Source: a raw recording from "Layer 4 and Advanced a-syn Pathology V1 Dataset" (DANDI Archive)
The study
The authors injected alpha-synuclein preformed fibrils, which seed Lewy-like aggregates, into mouse primary visual cortex (V1) and imaged neuronal calcium there in vivo, in layer 4 at 3-6 months and in Thy1-jRGECO1a mice at an advanced stage (11-13 months).

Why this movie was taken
It is one of many runs collected to follow V1 activity, and was not chosen for what it shows. Live Thy1-jRGECO1a mouse, 11 months after injection; the file does not say whether it got fibrils or was a control. Two-photon imaging of jRGECO1a, a red calcium indicator in excitatory neurons that brightens when they fire; it does not label aggregates. The run is labelled DG, read as drifting gratings; stimulus times are not stored. Left: fluorescence, fixed contrast. Right: same field, rise above each pixel's 30th percentile in this clip (dF/F), black 0% to white +51%; fine speckle is noise, embossed edges are tissue motion. The clip is 59.6 s from within a longer run: 150 frames, 0.4 s apart, each averaging 4 raw frames (10 Hz), rigidly aligned and smoothed in time and space, so brief events are blurred. Bleaching is not corrected. Scale not recorded; the picture may be rotated or mirrored.

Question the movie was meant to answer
During a visual stimulation run, does jRGECO1a fluorescence change in this V1 field, and if so where, when and in how many places?

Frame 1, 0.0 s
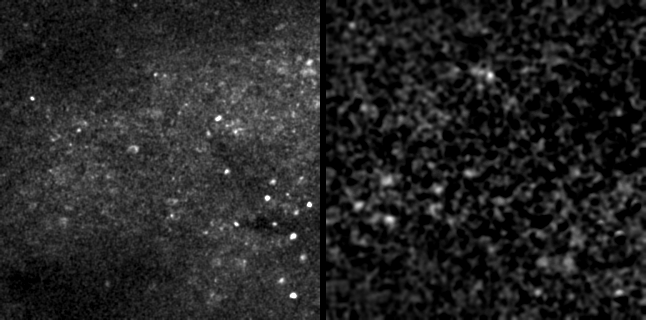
Excitatory neurons in this patch of mouse V1 carry jRGECO1a, whose fluorescence rises when spikes open voltage-gated calcium channels and calcium binds the sensor. In lightly anaesthetised Thy1-jRGECO1a mice the signal falls by half within 0.11 to 0.18 s of the last response peak to a grating (PMC6181368), so a glow lasting a second here would mostly mean continued spiking, blurred further by time averaging. A burst should appear in a soma or in the neuropil of dendrites and axons. In healthy V1, many such cells prefer a particular grating orientation or direction, so drifting gratings would be expected to recruit different sparse subsets in turn. Seeded alpha-synuclein could disturb that, but this animal's treatment is unknown.

At the start, the network is mostly quiet. Resting fluorescence comes from diffuse neuropil and a few faint somata, one with a dim centre, as expected when the sensor is kept out of the nucleus; darker areas are probably vessels or poorly labelled tissue. The brightest compact spots mostly show little rise in dF/F, so they are probably not firing cells. Sensor trapped in lysosomes, known in these mouse lines (PMC6181368), or lipofuscin in this aged cortex would fit, and they cannot be read as aggregates. A few small sites stand modestly above baseline, a cluster in the upper middle and several on the opposite flank, perhaps somata or processes finishing earlier transients. One frame cannot link them to a grating.

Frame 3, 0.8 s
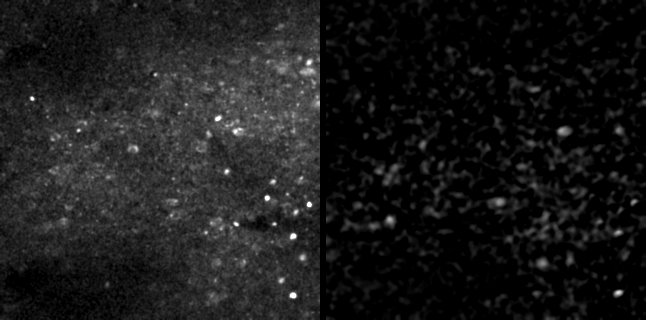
A few neurons appear to be taking up calcium while others stay quiet, so activity is sparse rather than field-wide. A compact site beside the bright spots right of centre climbs over the two steps, as does a faint soma-sized patch below the middle. Their rise and persistence fit the start of transients from small bursts of spikes, with calcium entering faster than pumps remove it. One dim soma on the left flank and another low on the right stay above baseline but are weaker by 0.8 s than at 0.4 s, probably the tail of earlier firing. The ring-shaped soma left of centre barely changes.

The drop in speckle is mostly lower noise after the first frame, but the mean level of the field also falls by about 5%, which noise cannot explain. Fading calcium in dendrites and axons or a small depth shift would both fit, so it is not evidence of active silencing. The upper-middle cluster I suggested might be ending a transient now looks doubtful: it sits on compact spots, one of which vanishes while a dark edge appears beside its neighbour, so tissue motion may explain it. Any tie to a grating remains unknown.

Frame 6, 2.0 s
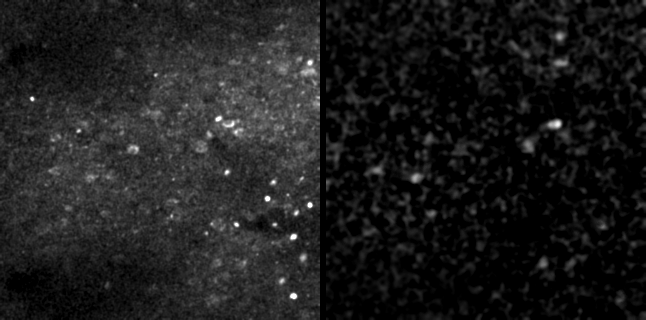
Firing passes from one small set of neurons to another, so activity stays sparse. The site right of centre that was rising at 0.8 s fades, as do the patch below the middle and the soma on the left flank, as expected when bursts end and pumps clear the calcium. Meanwhile, a crescent-shaped profile lights up by 1.6 s between two bright spots and is the strongest rise at 2.0 s. Those spots hold their positions, so sideways motion is an unlikely cause; it is probably a soma with sensor in the cytoplasm around an unlabelled nucleus, though a small focal shift cannot be excluded.

A ring-shaped soma just below it starts earlier, at 1.2 s, and is already dimming by 2.0 s, so these neighbours are not synchronous. Two sites further up build from 1.6 s, and another appears on the left flank at 2.0 s. Such staggered recruitment fits either differing visual preferences or spontaneous firing. The mean level of the field also climbs by almost 3% from 1.2 s, far more than noise allows; neuropil activity could do this, but so could a small depth shift.

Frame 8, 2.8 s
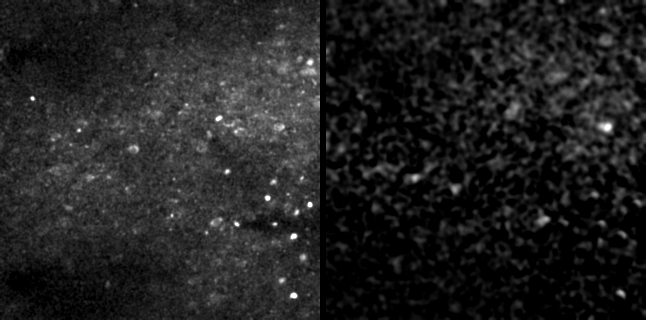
Local activity now seems to be joining the sparse somatic firing. A ring-shaped soma to the right of the earlier crescent-shaped cell starts to brighten at 2.4 s and is the strongest rise in the field at 2.8 s, as expected if a burst keeps adding calcium to its cytoplasm. Meanwhile the crescent-shaped cell falls sharply by 2.4 s and is near baseline by 2.8 s, so the two are active in sequence. The left-flank site persists but weakens, and another ring-shaped soma beside the dark gap lower right brightens.

Diffuse fluorescence around the newly active soma also builds over both steps, mainly in the upper right, while the lower left stays dark. That regional pattern fits summed calcium in dendrites and axons, making neuropil activity more plausible than at 2.0 s. A small focal shift could contribute: thin crescents now edge bright spots lower right, so those are probably motion. A grating response remains possible but untested.

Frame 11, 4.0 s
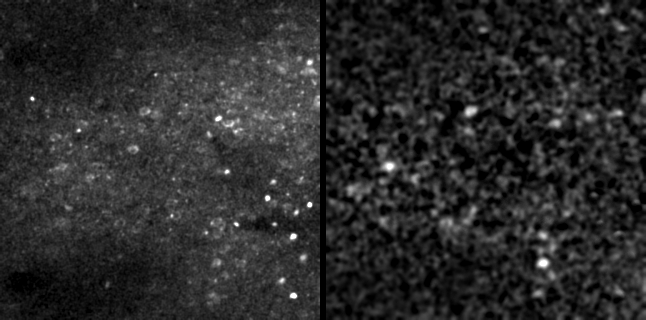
A new set of somata switches on together between 3.2 and 3.6 s, as the whole field brightens. The strongest are a soma below the dark gap, a ring-shaped soma left of the central bright spots and a patch on the left flank. The first and third strengthen further by 4.0 s, as expected if spikes keep adding calcium. The ring-shaped soma that dominated at 2.8 s holds through 3.2 s, then decays most of the way to baseline by 4.0 s, consistent with a burst ending and calcium being cleared.

The rise I saw at upper right at 2.8 s has spread: by 4.0 s every quarter of the field is about 10% above its level at 1.2 s. Bright spots stay within a fraction of a soma's width of their places, so sideways motion is not the cause, and summed calcium in dendrites and axons is a good candidate. The cell beside the dark gap changes outline as well as brightness, and a dark, probably vascular profile sharpens near the central spots, so a small depth shift may contribute. A shared drive such as a grating would fit both the joint firing and the broad rise, but remains untested.

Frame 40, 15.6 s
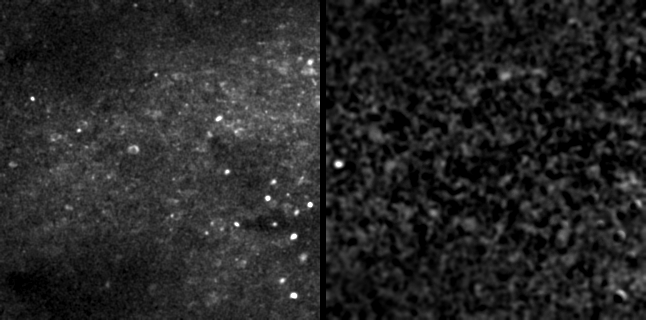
Single neurons keep taking turns, but every few seconds the whole field brightens and several fire together. Between such times the crescent-shaped cell fires its strongest burst so far, from about 6.4 to 7.6 s, joined at 7.2 s by a left-flank soma, and a site below the middle fires at 9.6 and 10.0 s. Around 12.0 to 12.4 s the soma below the dark gap and the ring-shaped soma left of the central bright spots light up together, as they did at 4.0 s, and a neighbour of the first peaks just after them, at 12.8 s. Such joint recurrence suggests shared input.

The field-wide level is high near 4.0, 7.6 and 12.4 s and starts up again at 15.6 s. The 12.4 s rise is about 12%. Summed calcium in dendrites and axons would explain it, and spacing of roughly four seconds hints at a repeating stimulus, though an axial brain shift could add to it.

Firing then thins to little more than one cell. A small soma at the far left edge brightens by 13.2 s, dims at 14.4 s and is bright again at 15.2 and 15.6 s, probably from two bursts. Crescents edging the spots at lower right show slight tissue motion.

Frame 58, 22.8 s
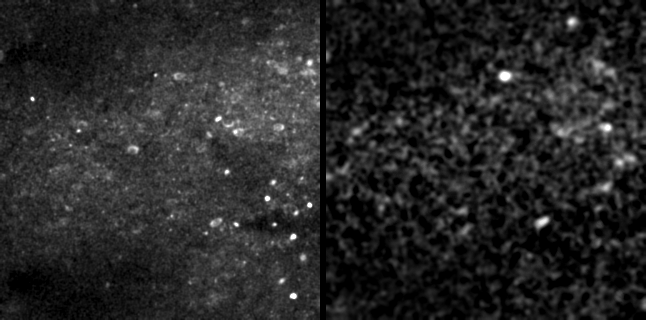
The network fires in two bouts, a first near 17 to 18 s and a larger one near 22.4 s. The ring-shaped soma beside the dark gap is strongly active from 16.8 to 18.0 s, and an upper-right soma follows from 17.6 s and fades over about two seconds. The left-edge soma is back at baseline by about 18 s. The crescent-shaped cell then has a small transient from 20.0 to 20.8 s. The ring-shaped soma rises again from 21.6 s, and by 22.4 s the far-right, upper-right and upper-middle somata have joined. The far-right and upper-right cells then dim while the upper-middle one still rises, so their bursts are not synchronous. Two cells firing in both bouts shows repeated recruitment of the same neurons.

The far-right soma matches the position of the cell that dominated at 2.8 s, and diffuse signal again builds around it, which makes local neuropil activity more plausible. Nearby bright spots hold position, so firing explains these rises better than motion. The field-wide level peaks near 16.0 and 20.0 s, continuing the four-second spacing, as a repeating stimulus would. Most of these somata peak between those times, so they need not share its timing; a grating or spontaneous firing remains possible.

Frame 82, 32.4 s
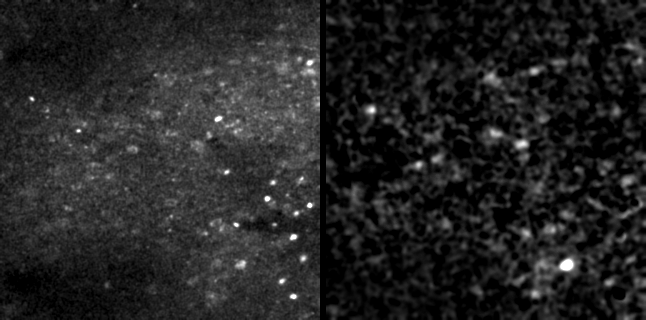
A group of neurons fires together again, and then brain motion obscures the network. At 24.0 to 24.4 s the soma below the dark gap, the ring-shaped soma left of the central bright spots, a right-flank site above the far-right soma and a lower-left site rise together by roughly a third to a half over their surroundings. The first two were also active at 4.0 and 12.4 s, so this is probably a set with shared input or visual preference. All fade by 25.2 s. At 28.0 to 28.4 s, with the field up about 13%, a different set lights up: two sites below the middle, one above the central spots and the crescent-shaped cell. Changing sets at field-wide peaks four seconds apart would fit gratings of different direction, though the directions are not known.

From 29.6 to 31.2 s nearly everything falls below baseline. Spots at the right edge smear and shift while most others barely move, and the probable vessel near the central spots sharpens, so the tissue is distorted and has probably changed depth. This should not be read as silencing.

By 32.0 s the strongest rise is the neighbour of the soma below the dark gap, the cell that followed it at 12.8 s. It stays bright at 32.4 s with a left-flank site and two central patches, which fits fresh bursts, though refocusing may contribute.

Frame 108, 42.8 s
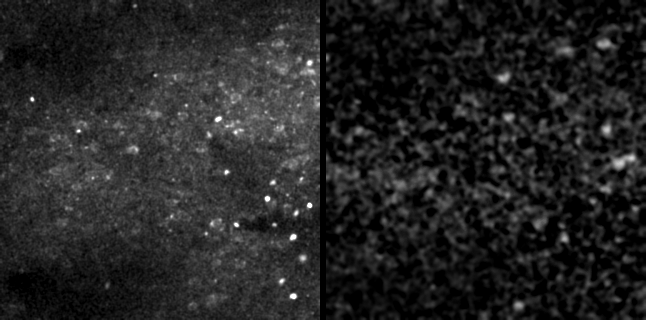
The far-right soma fires its strongest and longest train, at a time when its neighbours are mostly quiet. It lights by 34.8 s, peaks at 35.6 s at about twice its resting fluorescence, and peaks again near 37.6 and 39.2 s, so repeated bursts keep adding calcium before it is cleared. Another soma, higher in the upper right than the one active at 22.4 s, joins near 35.2 s and again at 38.8 to 39.2 s. The crescent-shaped cell is bright from 39.6 to 40.4 s and fades within about a second. All three are dark by 41.2 s.

The ring-shaped soma beside the dark gap rises at 41.2 s, while the general level is low, so field-wide brightening cannot explain it. The upper-middle and far-right somata follow and are bright at 42.0 and 42.4 s. Three cells of the 22.4 s group thus recur about 20 s later without its upper-right member, probably because they share inputs or visual preferences.

The field drops sharply at 33.2 s without the earlier distortion, then brightens near 36.0 and 40.0 s. Recovery on the same four-second beat suggests neuropil driven by a repeating stimulus, although its timing was not recorded.

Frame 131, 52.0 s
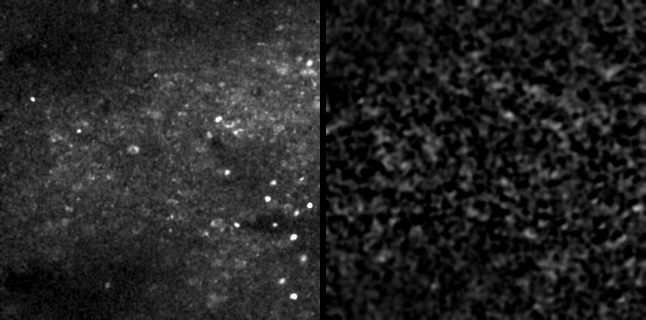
Members of the recurring group fire together at 44.0 s, before activity thins again. The soma below the dark gap, its neighbour, the right-flank site and the lower-left site all rise, as does a small site above the dark gap, while the ring-shaped soma left of the central spots, a partner at 24.4 s, stays nearly quiet. Recruitment therefore varies from one event to the next. Most have cleared their calcium by 45.6 s.

The site above the dark gap fires again at 48.0 s and strengthens at 48.4 s while the surrounding level falls, so local calcium entry is likely; it fades by about 49.2 s. The left-edge soma is bright at 49.2 and 49.6 s, when almost everything else is below baseline, so that dip is not loss of every cell's signal. By 51.2 s the far-right soma and a site right of centre are bright, both at positions already raised at 42.8 s, and both fade by 52.0 s.

Field-wide peaks fall near 44.0, 48.0 and 51.6 s with dips between them, again about four seconds apart. Calcium rising and falling in dendrites and axons with a repeating stimulus would produce this. Crescents at lower right show that some tissue motion persists.

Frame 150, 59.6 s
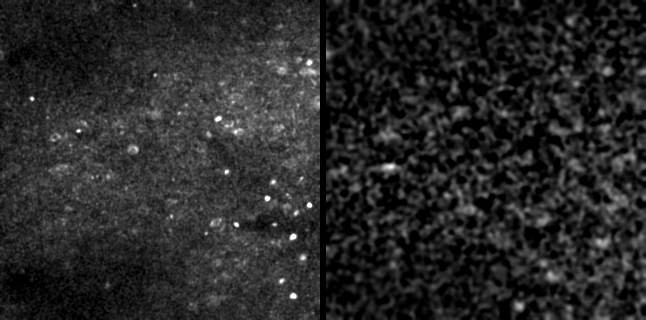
The recurring group fires once more, and the field-wide beat runs on to the end of the clip. The upper-right soma last seen at 22.4 s is strong from 54.0 to 54.8 s, with the ring-shaped soma beside the dark gap. At 56.0 to 56.4 s the soma below the dark gap, the ring-shaped soma left of the central spots and the right-flank site rise together, almost the same pattern as at 24.4 s, 32 s earlier. They fade by 57.2 s, as the ring-shaped soma beside the dark gap peaks again. A left-flank soma and a site near the right edge stay bright to about 58 s. By 59.6 s that soma has cleared its calcium, and a different one beside it, active at 4.0 s, is bright. Coarser speckle at the end is probably weaker smoothing.

Over the minute the field brightens about every 4.0 s, by roughly 4 to 18%. The fixed bright spots barely follow this and sideways motion lacks the period, so changes in laser power or lateral motion are unlikely causes. In other mice, V1 neuropil follows drifting gratings strongly and reliably (PMC5519560), and grating runs from two other mice of this study show a similar beat while three spontaneous runs lack it. The beat is therefore probably visually driven, although no stimulus times are stored. Recurrence after 32 s would fit a repeating set of directions, but the clip is too short to show it. Neither tuning nor any synuclein effect can be judged.

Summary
Excitatory neurons in this V1 patch fire sparsely and in turn, on top of a field-wide rhythm. Spikes let calcium in and jRGECO1a brightens; most transients fade within a second or two, and longer ones imply continued spiking. The whole field brightens about every 4.0 s, by roughly 4 to 18%, probably through calcium in dendrites and axons. At several of these peaks the same group lights up together: the soma below the dark gap, a ring-shaped soma left of the central bright spots, a right-flank site and a lower-left site, in varying combinations, at 4.0, 12.4, 24.4, 44.4 and 56.4 s. Other cells fire between peaks. The ring-shaped soma beside the dark gap and an upper-right soma are strong near 17 to 18 s, and both join the far-right and upper-middle somata around 22.4 s. Brain motion distorts the field from about 29 to 32 s. The far-right soma fires the strongest train, from about 34.6 to 39.5 s, reaching twice its resting level, with a further burst near 42 s. A left-flank soma is bright at 59.6 s.

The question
Largely answered for where and when. Some 25 sites away from the fixed bright spots rise more than 25% over their surroundings, and about 40 exceed 20%; no equal downward events occur. Clear cases are the far-right soma (2.8, 22.4, 35.6 and 42.4 s), the crescent-shaped cell (6.8 and 40.0 s), the soma below the dark gap (4.0, 12.4, 24.4, 44.4 and 56.4 s) and its neighbour (32.4 s). The field-wide 4.0 s beat is probably a response to the repeated stimulus: fixed spots barely follow it, sideways motion lacks that period, grating runs from two other mice share it, three spontaneous runs lack it, and V1 neuropil is known to follow gratings (PMC5519560). It remains inferred, since stimulus times are missing. The low near 30 s is confounded by tissue distortion. Tuning cannot be read, and one animal of unknown treatment says nothing about synuclein.

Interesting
First, the patterns at 24.4 and 56.4 s are nearly the same across active cells, and 32 s separates other repeats too, such as the soma below the dark gap and its neighbour at 12.4 and 44.4 s. Eight directions at 4 s each would take 32 s, but that is a guess, and 20 s separations also match well. Fewer than two such cycles fit in the clip; the full run and stimulus log would settle it.

Second, the far-right soma fires a five-second train that outlasts one beat, while many other transients are briefer. It could prefer a particular grating, be modulated by arousal, or be unusually excitable. Aligning its trace to stimulus and locomotion logs, then comparing spontaneous runs, would separate these.

Third, the compact bright spots persist all minute with little change beyond motion edges. Sensor in lysosomes, reported in these mouse lines (PMC6181368), or lipofuscin is plausible, with moderate confidence that they are not firing somata. Emission spectra, unlabelled littermates, and post-mortem LAMP1 and phospho-synuclein staining could identify them.

